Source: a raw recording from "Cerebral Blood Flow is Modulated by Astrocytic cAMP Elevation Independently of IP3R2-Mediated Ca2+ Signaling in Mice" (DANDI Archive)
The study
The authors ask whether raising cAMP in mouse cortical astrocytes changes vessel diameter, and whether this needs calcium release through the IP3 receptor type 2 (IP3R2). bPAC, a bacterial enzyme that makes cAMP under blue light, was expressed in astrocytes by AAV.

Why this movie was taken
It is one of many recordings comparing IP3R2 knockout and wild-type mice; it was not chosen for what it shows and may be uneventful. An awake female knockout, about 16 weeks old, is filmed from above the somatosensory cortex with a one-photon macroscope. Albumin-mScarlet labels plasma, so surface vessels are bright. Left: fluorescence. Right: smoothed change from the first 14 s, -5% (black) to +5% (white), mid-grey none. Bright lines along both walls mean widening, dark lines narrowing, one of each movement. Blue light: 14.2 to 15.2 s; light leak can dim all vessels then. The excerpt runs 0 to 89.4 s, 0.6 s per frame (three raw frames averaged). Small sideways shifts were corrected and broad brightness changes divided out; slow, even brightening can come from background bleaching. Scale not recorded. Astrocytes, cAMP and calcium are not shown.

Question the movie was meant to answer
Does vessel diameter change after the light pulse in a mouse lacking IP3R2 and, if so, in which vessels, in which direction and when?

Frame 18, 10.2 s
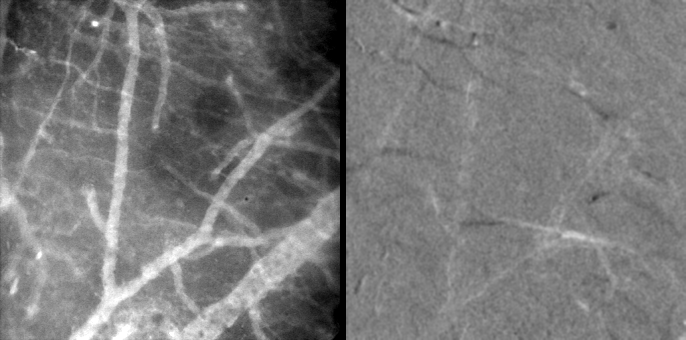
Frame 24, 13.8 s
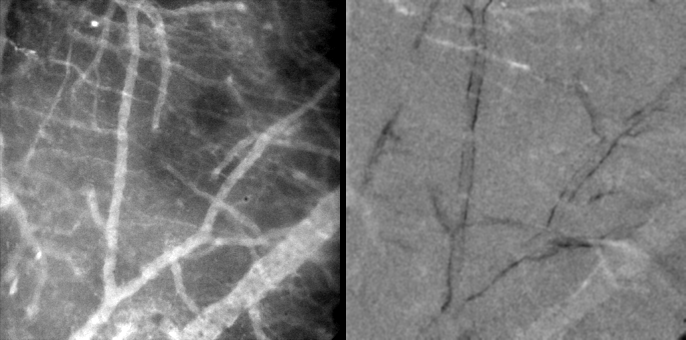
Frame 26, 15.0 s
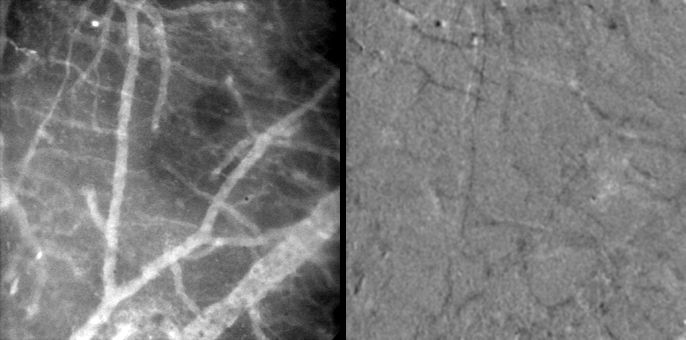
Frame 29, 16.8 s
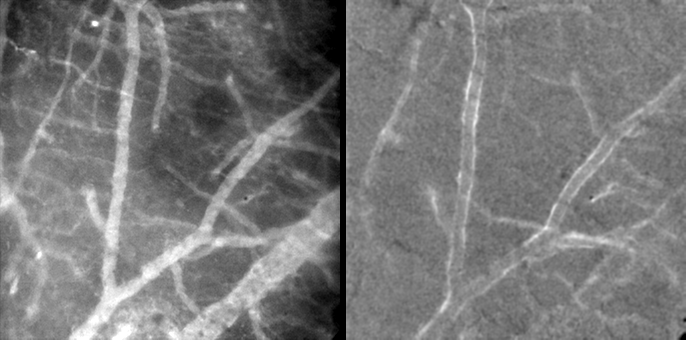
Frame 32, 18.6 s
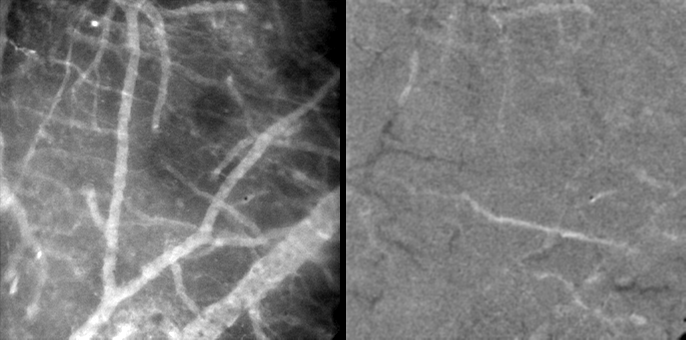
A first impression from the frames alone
Brief tree-wide arterial dilation just after the light pulse in an IP3R2 knockout, followed by undershoot. Seen: paired bright wall lines appear at 15.6 s, reach about 11% above the pre-light mean at 17.4 s, are gone by 18.6 s and reverse to about 8% narrow at 19.2-19.8 s. This exceeds every pre-light swing (about 7%). Another recording of the same mouse gave a similarly timed, larger dilation. Known: blue light alone can dilate arterioles [PMC5290324]. Inference: smooth muscle relaxed through an IP3R2-independent route, which could be an astrocytic cAMP signal, arousal or direct photorelaxation. The short duration fits arousal or direct light better than a lasting cAMP rise.

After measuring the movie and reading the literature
Brief artery widening after light, repeated without light
In an awake mouse lacking IP3R2, the brain-surface arteries widened together by about a tenth for about three seconds just after a blue flash, but they widened even more 20 seconds later with no recorded flash, so this may be a brief alerting response on top of normal artery pulsation and is no proof of an astrocyte signal.

The tests that would name the cause, opsin-free or sham-light mice and a record of arousal, could not be run. What can be said is what the arteries did.

In this awake IP3R2 knockout, all seven measured segments of one arterial tree widen together after the flash: from 6.9% narrow at 14.4 s to 11.4% wide at 17.4 s, near baseline at 18.6 s. The large vein does not change and residual shift is about a tenth of a pixel, so this is a real calibre change. Averaging three raw frames blurs its timing but cannot create it.

The rest of the film changes the reading. These arteries cycle continually by about 7%. The narrowing before the dilation begins at 13.8 s, before the light, and the later 'undershoot' is no deeper than ordinary troughs. At 37.8-40.2 s the same tree widens by 14.3% with no recorded pulse. The reader's own refutation test is thus partly met after the pulse, though not in the short baseline. Alone, this trial is weak evidence for light (p = 0.022-0.037).

The other recordings help. Light-timed dilation is clear in two of three other knockout movies, one from the same mouse, and weak in the third; together p = 0.001-0.002. So the event is probably light-linked in these knockouts. The two wild types, blurred or venous, cannot serve as a contrast.

Why does light do this? A study with nearly the same preparation found that blue light dilated arterioles by 17.9% in opsin-free mice, as much as with an opsin, and proposed visual sensing and startle (PMC10487464). Movement-linked pial dilation is established (PMC8802326). In the three movies with clear dilation, the largest image motion falls at the pulse, and in one of them large unlit dilations follow motion bursts. Against this, the main movie's unlit event has no such burst, its motion events predict nothing, and lasting displacement at the pulse is exceptional in only two of six movies, one a wild type with little dilation; light leak may fake part of the motion. Arousal is therefore an inference, at 55%. Direct photorelaxation (PMC5290324) remains open. A cAMP rise should outlast the flash (inference), yet the mean from 18.6 to 60 s is 0.6% above baseline.

The dilation is real and probably light-linked, but ordinary. New at most is its occurrence in IP3R2 knockouts with bPAC, and IP3R2-independent hyperaemia is already reported (PMC3681769, abstract). The source paper, reachable only by title and record, addresses the same question.

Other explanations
1. Direct blue-light relaxation of arterial muscle: about 18%. For: known in naive mice, a single 100 ms, 5 mW pulse dilating arterioles 14%, veins unaffected (PMC5290324). Against: equal or larger unlit events. Power is unknown here; PMC10487464 argues its wide-field LED is weaker per volume but does not exclude it.

2. Spontaneous coincidence in this one recording: about 13%. For: p = 0.022-0.037 only, and a larger unlit event. Against: light-timed dilation in the other three knockout movies, combined p = 0.001-0.002.

3. Astrocytic cAMP from bPAC, acting without IP3R2, as the cause of this early transient: about 12%. For: the source title claims such a route. Against: no sustained widening in the main movie, while cAMP should outlast the pulse (inference). A small later component is not excluded elsewhere: +2.4% in 16130433, +2.2% in 16130417 and 16130421, within slow drift.

4. Movement, focus or light-leak artefact: about 2%. Against: stable vein, shift near 0.1 px against widening of about 1.2-1.5 px, peak 2.2 s after light-off.

An attempt to use frame noise as an independent leak marker was uninformative: frames in the pulse were not clearly different. That the 39.6 s event was unlit rests on the recorded events.

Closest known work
PMC10487464 (opened, passages read; nearest). Same: awake mice, thinned skull over somatosensory cortex, Alb-mScarlet plasma, macroscope, blue LED; arterioles transiently dilate (14.5% with opsin, 17.9% in opsin-free controls, p = 0.07), attributed to visual sensing and startle. Differs: Opto-alpha1AR rather than bPAC, 3 s pulse, not IP3R2 knockout, response said to last 10 s. Left as new: only that the same kind of transient occurs in IP3R2 knockouts with bPAC and is briefer here, in one to three animals.

PMC5290324 (opened, passages read). Same: blue light dilates arterioles and not veins in naive mice. Differs: fibre over cranial window, olfactory bulb for vessels, stronger local light.

PMC8802326 (opened, passages read). Same: brief body or whisker movements dilate pial arteries in awake mice and drive much spontaneous 'vasomotion'. Differs: no light or knockout.

PMC3681769 (abstract only). IP3R2 knockouts have normal hyperaemia to whisker stimulation and similar flow responses to basal forebrain stimulation. Differs: laser Doppler, no light.

PMC4468581 (abstract only). Astrocytic ChR2 and blue light: fast transient flow increase, onset 0.7 s. Differs: anaesthetised, ChR2 rather than cAMP.

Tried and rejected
- Motion, focus or leak as the source of the widening: rejected.
- A distinct undershoot: rejected, as its depth equals ordinary troughs.
- A general motion-then-dilation rule: supported in 16130427 (lag correlation 0.55; rise 8.1 after 6 motion events against 2.9 overall); suggestive in 16130433 (8.4 after 2 events against 4.3) and 16130417 (5.2 after 2 against 1.5, one of the two showing no rise); not supported in the main movie (0.24; 4.5 after 4 events against 5.0).
- Lasting displacement as proof of real movement at the pulse: withdrawn as general evidence; exceptional in 2 of 6 movies only.
- Frame noise as leak marker: uninformative.
- Knockout versus wild type: dropped. Wild-type fields lack well-focused pulsating arteries; some ROIs failed (16130417 'vertR', 16130406 'Ldark', 16130433 'A_right'). The two wild types combined do give a small light-timed rise (p = 0.009, height p = 0.029), in vessels of uncertain type.
- A sustained cAMP-like plateau: not seen in the main movie.

